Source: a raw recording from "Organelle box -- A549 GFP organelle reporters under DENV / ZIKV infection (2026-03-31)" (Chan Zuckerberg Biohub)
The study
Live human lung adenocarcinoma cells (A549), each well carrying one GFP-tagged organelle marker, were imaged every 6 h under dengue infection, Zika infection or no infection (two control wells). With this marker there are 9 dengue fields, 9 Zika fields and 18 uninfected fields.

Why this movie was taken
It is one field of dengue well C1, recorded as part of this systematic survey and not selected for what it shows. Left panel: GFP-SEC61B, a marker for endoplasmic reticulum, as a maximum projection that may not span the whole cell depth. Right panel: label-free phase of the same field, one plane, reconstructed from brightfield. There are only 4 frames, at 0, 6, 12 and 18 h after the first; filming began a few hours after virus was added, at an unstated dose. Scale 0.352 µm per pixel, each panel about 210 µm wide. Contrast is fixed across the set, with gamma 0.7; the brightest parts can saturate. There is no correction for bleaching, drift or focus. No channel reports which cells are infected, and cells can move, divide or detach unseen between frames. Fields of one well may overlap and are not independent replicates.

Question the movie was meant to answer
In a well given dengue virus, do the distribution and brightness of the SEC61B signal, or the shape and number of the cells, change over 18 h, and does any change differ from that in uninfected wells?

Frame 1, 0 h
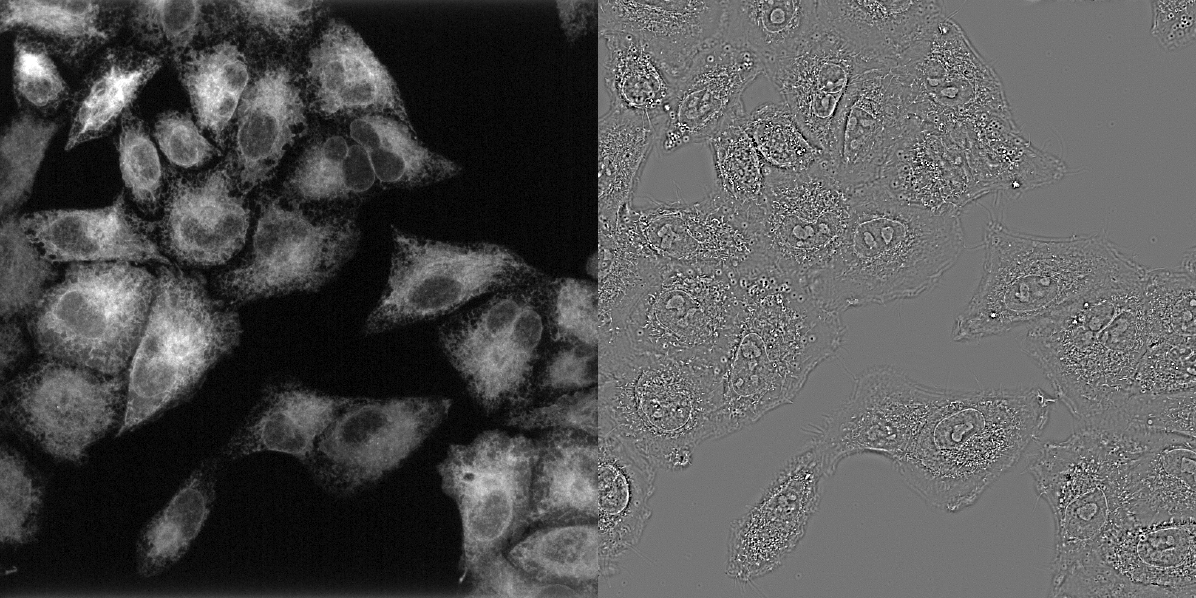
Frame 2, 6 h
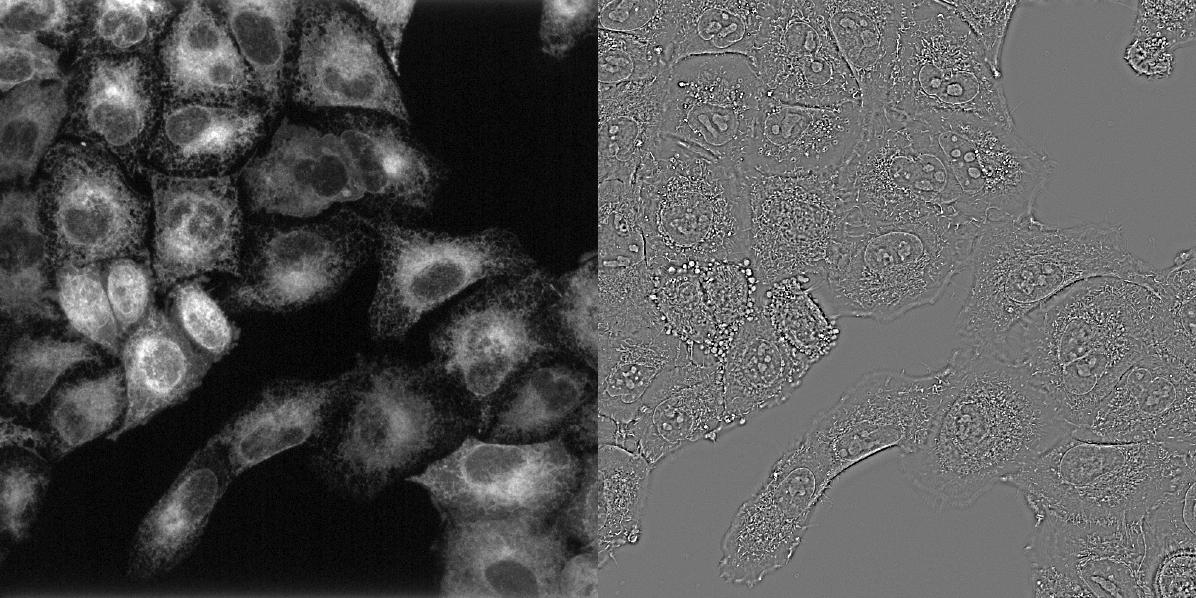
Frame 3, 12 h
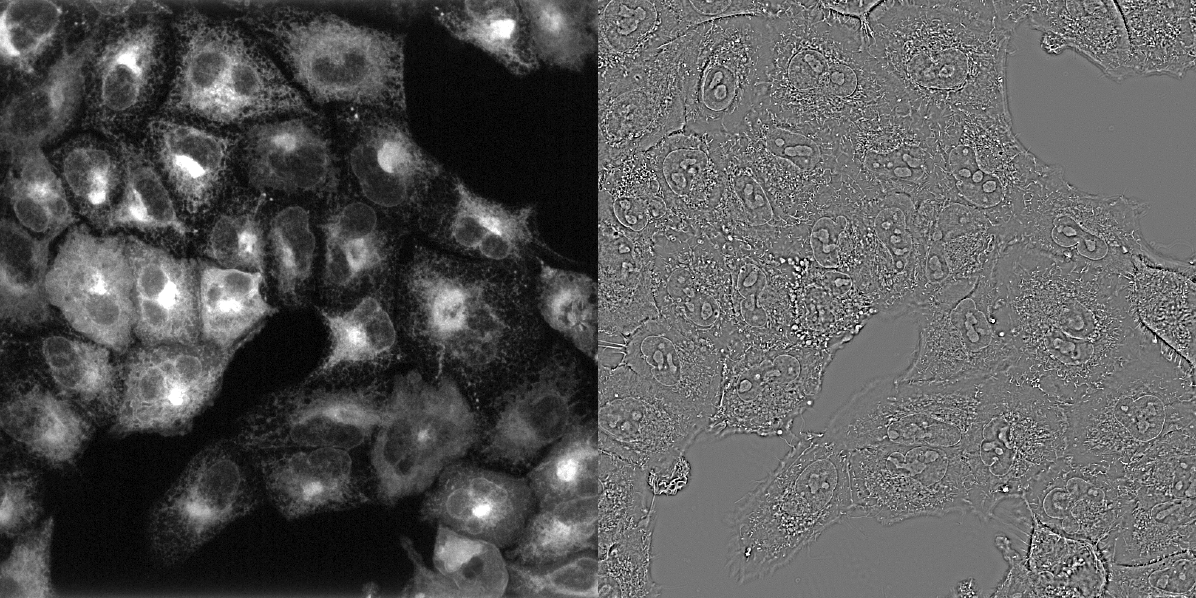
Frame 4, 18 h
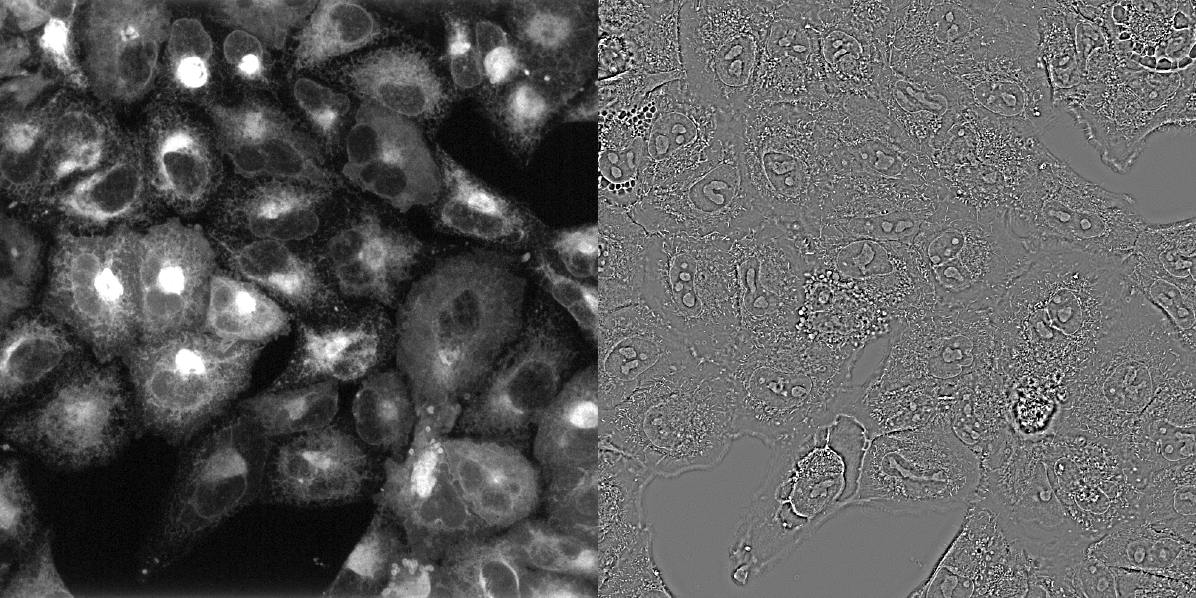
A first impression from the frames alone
ER gathers into compact masses mainly between 6 and 12 h, then consolidates. Sharp juxtanuclear SEC61B masses go from about 2 and 6 at 0 and 6 h to 23 and 30 at 12 and 18 h, while the compared uninfected fields never exceed 4. Most of the rise falls in one 6 h interval, so many cells change within a narrow window despite differing shape and marker level. Mean SEC61B per cell area does not rise, which points to redistribution. Known flavivirus work describes perinuclear ER compartments, so the novelty is mainly the near-synchrony in live cells; infection of individual cells is not shown.

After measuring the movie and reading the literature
Cell membrane network clumps beside nucleus in dengue-exposed cells
At 18 h, 80 of 113 cell regions in three fields of one dengue well and 20 of 36 in one Zika field had a strong bright concentration of their internal membrane network, usually a lump beside the nucleus, against 9 of 67 in two uninfected fields; this is a known effect of these viruses, although which cells were infected was not seen.

The test that would settle cause, an infection marker in each cell, cannot be run on this archive. What follows is a comparison of one dengue well and one Zika well with two uninfected wells.

In the dengue field the ER marker starts as a broad network. By 12 h many cells carry a compact bright body against the nucleus while the outer network looks thinner. At 18 h, 80 of 113 cell regions in three dengue fields and 20 of 36 in a Zika field pass a strong-concentration rule, against 9 of 67 in one field from each uninfected well. The rule is thus not specific in single cells, and was not scored blind. Automatic mass counts in the main field go 3, 7, 25, 35; other dengue fields reach 35 and 45, Zika 27, controls never more than 5. Wider windows and uncorrected gamma weaken this split. A control field as crowded as the main one has 2 masses.

Could processing have made it? Projection, contrast and resizing are the same in the controls, nuclear rims stay sharp, and smoothing keeps the difference. Projection and clipping do make mass size and brightness unreliable. Mean signal per covered area is flat, even if clipped pixels were twice as bright. That favours redistribution but, with depth possibly missing, does not prove it.

Timing supports the first reader better than I first wrote. Six to 12 h holds the largest share of the rise in 23 of 24 combinations of dengue field and setting, though the share in the main field varies from 33% upward with the setting. Near-synchrony does not follow: 10 of 30 regions in the main field already pass at 6 h, against 3 of 27 at the start. A steep population rise, sampled every 6 h, is what one inoculation with ordinary spread would give. Consolidation is mixed: median mass area falls from 12 to 18 h in all three dengue fields, while four of four conspicuous cells followed by position have larger masses.

The best explanation, about 88%, is the perinuclear replication compartment that flaviviruses build by gathering host ER. Infection of the cells and viral content of the masses are inferred. A non-specific response to the inoculum stays possible.

The literature already holds this. PMC10754076 filmed the clustering, measured the redistribution and plotted the percentage of cells with compartments rising rapidly from 16 h, with dengue in its supplement. PMC9640912 tied a perinuclear ER rise in dengue-infected live cells to an infection reporter. What remains is a further case in A549 cells with SEC61B: useful validation of the archive, not a new finding.

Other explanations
1. General stress, interferon or cell-injury response, or an inoculum component, without replication compartments: about 7%. Cannot be tested here (no inactivated virus, no mock stated). Most mass-bearing cells look flat with normal nuclei and nucleoli in phase (by eye), which argues against death only.
2. Well effect unrelated to virus: about 3%. Two virus wells agree and two control wells agree, but well number is tiny.
3. Crowding or culture age: about 1%. At 18 h control B1 field 6 has covered area 0.86 against 0.87 in main, with 2 against 35 masses.
4. Projection, focus, clipping or display: about 1% for the whole difference. Same projection and contrast apply to controls; nuclear rims and ER net stay sharp; high-frequency index 0.109-0.116 in main; the split survives heavier smoothing. Projection can enlarge or brighten a mass where a cell is thicker, so size and intensity are not trusted.
5. True cell synchrony: a separate claim about timing, not an alternative cause; not supported. In main 10 of 30 regions already pass at 6 h against 3 of 27 at 0 h.

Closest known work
Nearest: PMC10754076 (opened, passages). Zika, and dengue in its supplement, concentrate ER in perinuclear main replication compartments. Same: location, live ER reporter, redistribution (50.9% of ER in the compartment against 26.7% in the like region of controls), and a plotted time course of the percentage of cells with compartments, rising rapidly from 16 h; >80% of infected cells at 32 h. Differs: filmed example in HeLa, mainly Zika, another ER marker, viral stains.
PMC9640912 (opened, passages): dengue-infected live U2OS cells every 20 min for 20 h; perinuclear ER signal rises with time and with an infection reporter, not in mock. Differs: cell line, intensity rather than compact masses.
PMC7708840 (not opened; abstract): Zika induces dense tubular matrices in central ER. PMC11915877 (not opened; abstract): Japanese encephalitis virus NS1 concentrates ER perinuclearly.
Left as new: only the A549/SEC61B case and its counts in one well per virus; no new phenomenon.

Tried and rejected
Fixed absolute thresholds (0.4, 0.55): confounded by marker level, as bright cells pass whole; controls give up to 34 and 10 blobs. Gamma-encoded and 40 px window counts: weak discrimination. Largest area above 2.5x cell median: 39 of 67 control regions have blobs >=60 px at 18 h because thin margins lower the median, so not used. Per-cell threshold of 3: uninfected 24% and 38% pass at 18 h, so it separates less well than 3.5. Cell matching through time was done for only four conspicuous cells; full tracking was not attempted at 6 h spacing. Small ring-shaped ER bodies in Zika field 5 and one giant cell of DENV8 differ in form and were not pursued; they may add to the Zika counts.

